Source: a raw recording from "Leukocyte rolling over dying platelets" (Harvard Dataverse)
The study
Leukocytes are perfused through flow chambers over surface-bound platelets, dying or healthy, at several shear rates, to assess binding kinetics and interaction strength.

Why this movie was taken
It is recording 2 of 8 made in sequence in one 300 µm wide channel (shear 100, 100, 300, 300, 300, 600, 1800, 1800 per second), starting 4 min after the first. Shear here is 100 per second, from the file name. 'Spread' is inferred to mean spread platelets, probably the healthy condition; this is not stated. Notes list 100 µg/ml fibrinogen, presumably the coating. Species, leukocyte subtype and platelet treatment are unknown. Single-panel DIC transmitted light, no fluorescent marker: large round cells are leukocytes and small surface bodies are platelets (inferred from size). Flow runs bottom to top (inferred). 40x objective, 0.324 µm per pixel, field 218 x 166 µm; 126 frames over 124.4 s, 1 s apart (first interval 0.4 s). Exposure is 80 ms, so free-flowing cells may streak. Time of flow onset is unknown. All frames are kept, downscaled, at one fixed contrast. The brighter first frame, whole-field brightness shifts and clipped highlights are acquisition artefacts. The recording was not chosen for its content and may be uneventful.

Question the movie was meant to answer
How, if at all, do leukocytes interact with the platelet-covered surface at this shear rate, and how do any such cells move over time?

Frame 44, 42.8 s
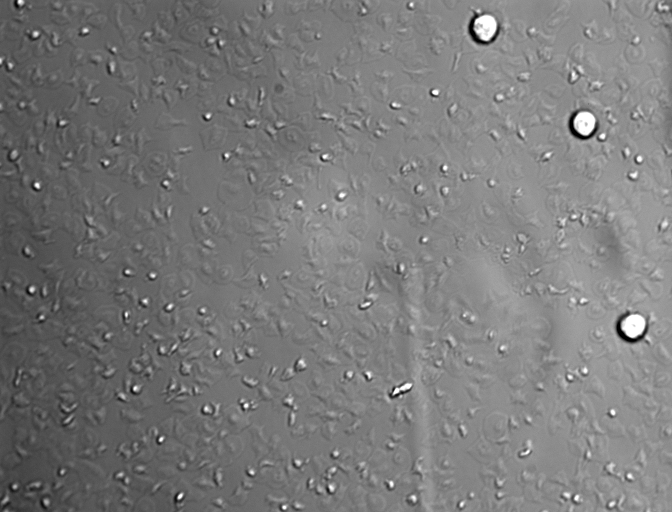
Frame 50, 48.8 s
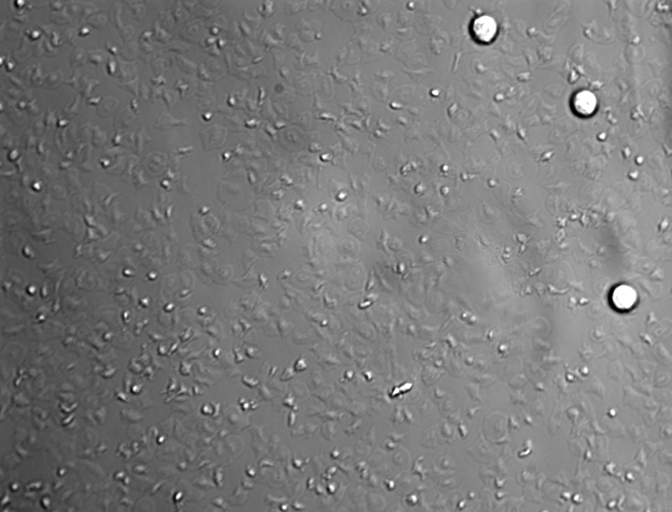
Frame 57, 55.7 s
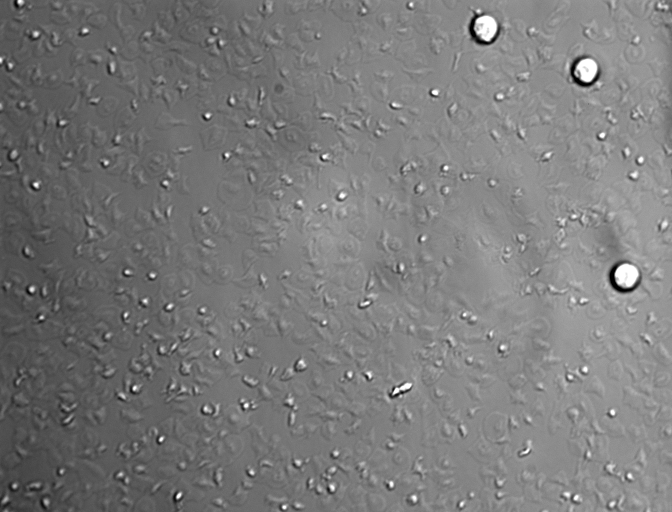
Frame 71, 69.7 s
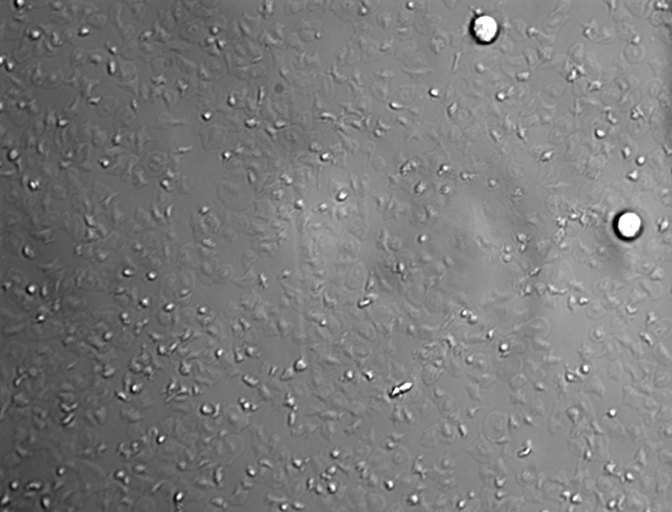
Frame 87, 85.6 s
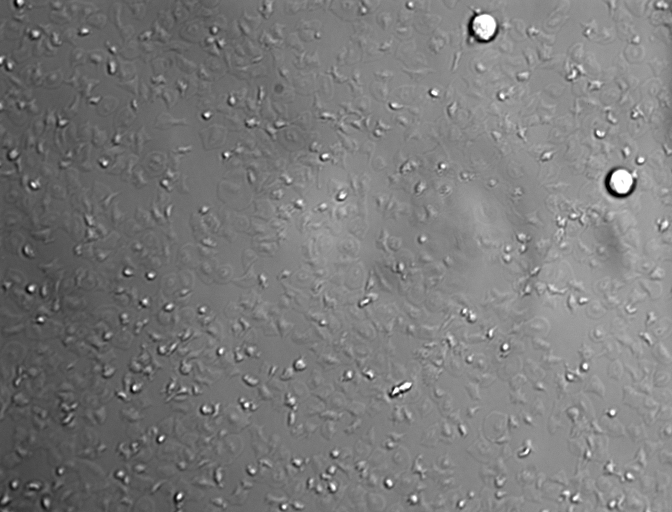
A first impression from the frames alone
A second leukocyte is held for less than two seconds in the wake of the arrested one. Seen: at 63.7 s a crisp round leukocyte touches the downstream side of the arrested cell. My notes record it absent one second before and after. Free cells streak tens of micrometres in the 80 ms exposure, so this one was almost stopped. A brief halt of flow is unlikely, because both rollers quickened around the same second. Established: adherent leukocytes can capture passing ones through L-selectin and PSGL-1. Inference: this may be failed secondary capture, or a short platelet tether in a sheltered wake. It is the only new contact seen fully in view, and it occurs beside a bound cell rather than on open platelets.

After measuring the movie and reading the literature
Passing white cell braked beside a stuck one
In one frame of a one-per-second movie, a flowing white blood cell appears nearly stopped against the downstream side of a stuck white blood cell, but it lies half out of view, so whether it let go or simply rolled out of the picture cannot be told.

What cannot be settled comes first. The cell is cut by the outflow edge and seen in one frame, so its dwell time and release were not measured, and no ligand was blocked or labelled, so the bond was not tested.

What is seen is real. In frame 65 (1 of 126) a leukocyte sits against the downstream side of a nearly stationary leukocyte and is absent a second before and after. The rim-fitted centres are 28.2 px (9.1 um) apart, about the sum of the radii. It is as sharp as attached cells: blur is at most about 3 px in 80 ms, or 12 um/s, while free cells mostly streak 20 um or more. Flow was running. A cell from free flow had been braked beside the bound one.

The first reading overreaches elsewhere. About 5.5-6 um more movement would hide the cell, so 'held for less than two seconds' describes the view. Known rollers moved that fast in 3 of 63 and 1 of 125 steps. Only one roller sped up; the two speeds correlate at 0.25.

It does not repeat in two other spread-platelet movies, which hold few cells. In the inferred dying-platelet movie, 4 of 4 one-frame stops touched another leukocyte, 3 of them directly downstream. Of 53 interior arrivals, 18 landed within 35 px of a bound cell, against 7.1-7.5 expected with flow lane or place held fixed. Removing one arriving group and probable fast rollers leaves 11 of 36 against 5.5-6.3 (p 0.01-0.03). Only 5 of the 18 lie on the downstream axis, and some are movers or overlapping cells. So the support is modest, and comes from a different platelet condition.

The best reading is ordinary braking or secondary capture by a bound leukocyte (about 60%, inferred). The main rival is a platelet contact at the same spot (about 28%); wake hydrodynamics alone was not computed.

Secondary capture through L-selectin and PSGL-1 is established: PMC5437312 describes flowing neutrophils tethering to rolling ones and transferring to the surface, blocked by anti-L-selectin. The dataset record does not mention it and no source paper was found. This is one edge-cut frame of a known behaviour, so interest is low. Fast imaging with the bound cell centred, with and without L-selectin blockade, would settle both the cell's fate and the bond.

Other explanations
1. Platelet tether or new rolling contact that happens to be beside A, about 28%. For: platelets everywhere, and a small body at A's downstream edge; a single event on spread platelets cannot show preference. Against: the contact is exactly on A's downstream axis, and 4 of 4 one-frame stops in the dying movie touch a leukocyte, whereas chance would put about 13-16% of arrivals that close (7.1-7.5 of 53). Overlaps with the best explanation, since A may deflect cells to the platelets.
2. Purely hydrodynamic slowing in A's wake, about 8%. Against: at most about 12 um/s. Wake flow was not computed.
3. Cell passing above A without contact, about 3%. Against: sharp, same focus as surface cells. Height and a gap up to about 1 um are not resolved.
4. Flow halt, composite or repeated frame, under 1%: streak in frame 65, rollers and platelets consistent.
Fate: detached or rolled out of view. Leaving by rolling needs about 5.5 um/s for 1 s; B did that in 3 of 63 steps and C in 1 of 125. A newly captured cell may roll faster, so undecided.

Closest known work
PMC5437312 (opened, passages) is the nearest: in vitro, flowing neutrophils use L-selectin-PSGL-1 to tether to neutrophils already rolling on P- or E-selectin, then transfer to the chamber surface; anti-L-selectin blocked all secondary interactions. Same: flow chamber, flowing leukocyte engaging a bound one. Differs: its data are mouse bone-marrow neutrophils on purified selectin with blocking; here platelets, no blocking, one edge-cut frame. What is left as new: at most the possible sub-second, directly downstream stops on platelet monolayers, untested.
PMC2193449 (Eriksson 2001, primary and L-selectin-dependent secondary capture; cited within PMC5437312): tried, not in the open collection; title only.
PMC507536 (recalled lead on neutrophil-neutrophil L-selectin/PSGL-1 interaction): tried, not in the open collection; not tested.
PMC8113856 and PMC4928115: seen in search results only, not opened.

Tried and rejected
Flow-halt or frame artefact: rejected. Could processing have made it? No projection or averaging is involved: each frame is a single exposure. Downscaling and contrast clipping can shift rim grey values but cannot add a cell; the same processing applies to the reference cells. What the excerpting does produce is the apparent brevity: the field edge and the 1 s interval cut off the cell's later path. First bright-blob detector missed the event because it is cut by the edge; a two-sided difference search recovers it. Short-track list in the dying movie was mostly segmentation breaks; a check's list was mostly rollers and truncated; neither was used for counts. Uniform-placement null of a check (34% versus 8%) was too lenient and is replaced by the lane- and place-matched nulls of a check. Synchronised quickening of both rollers: not supported.

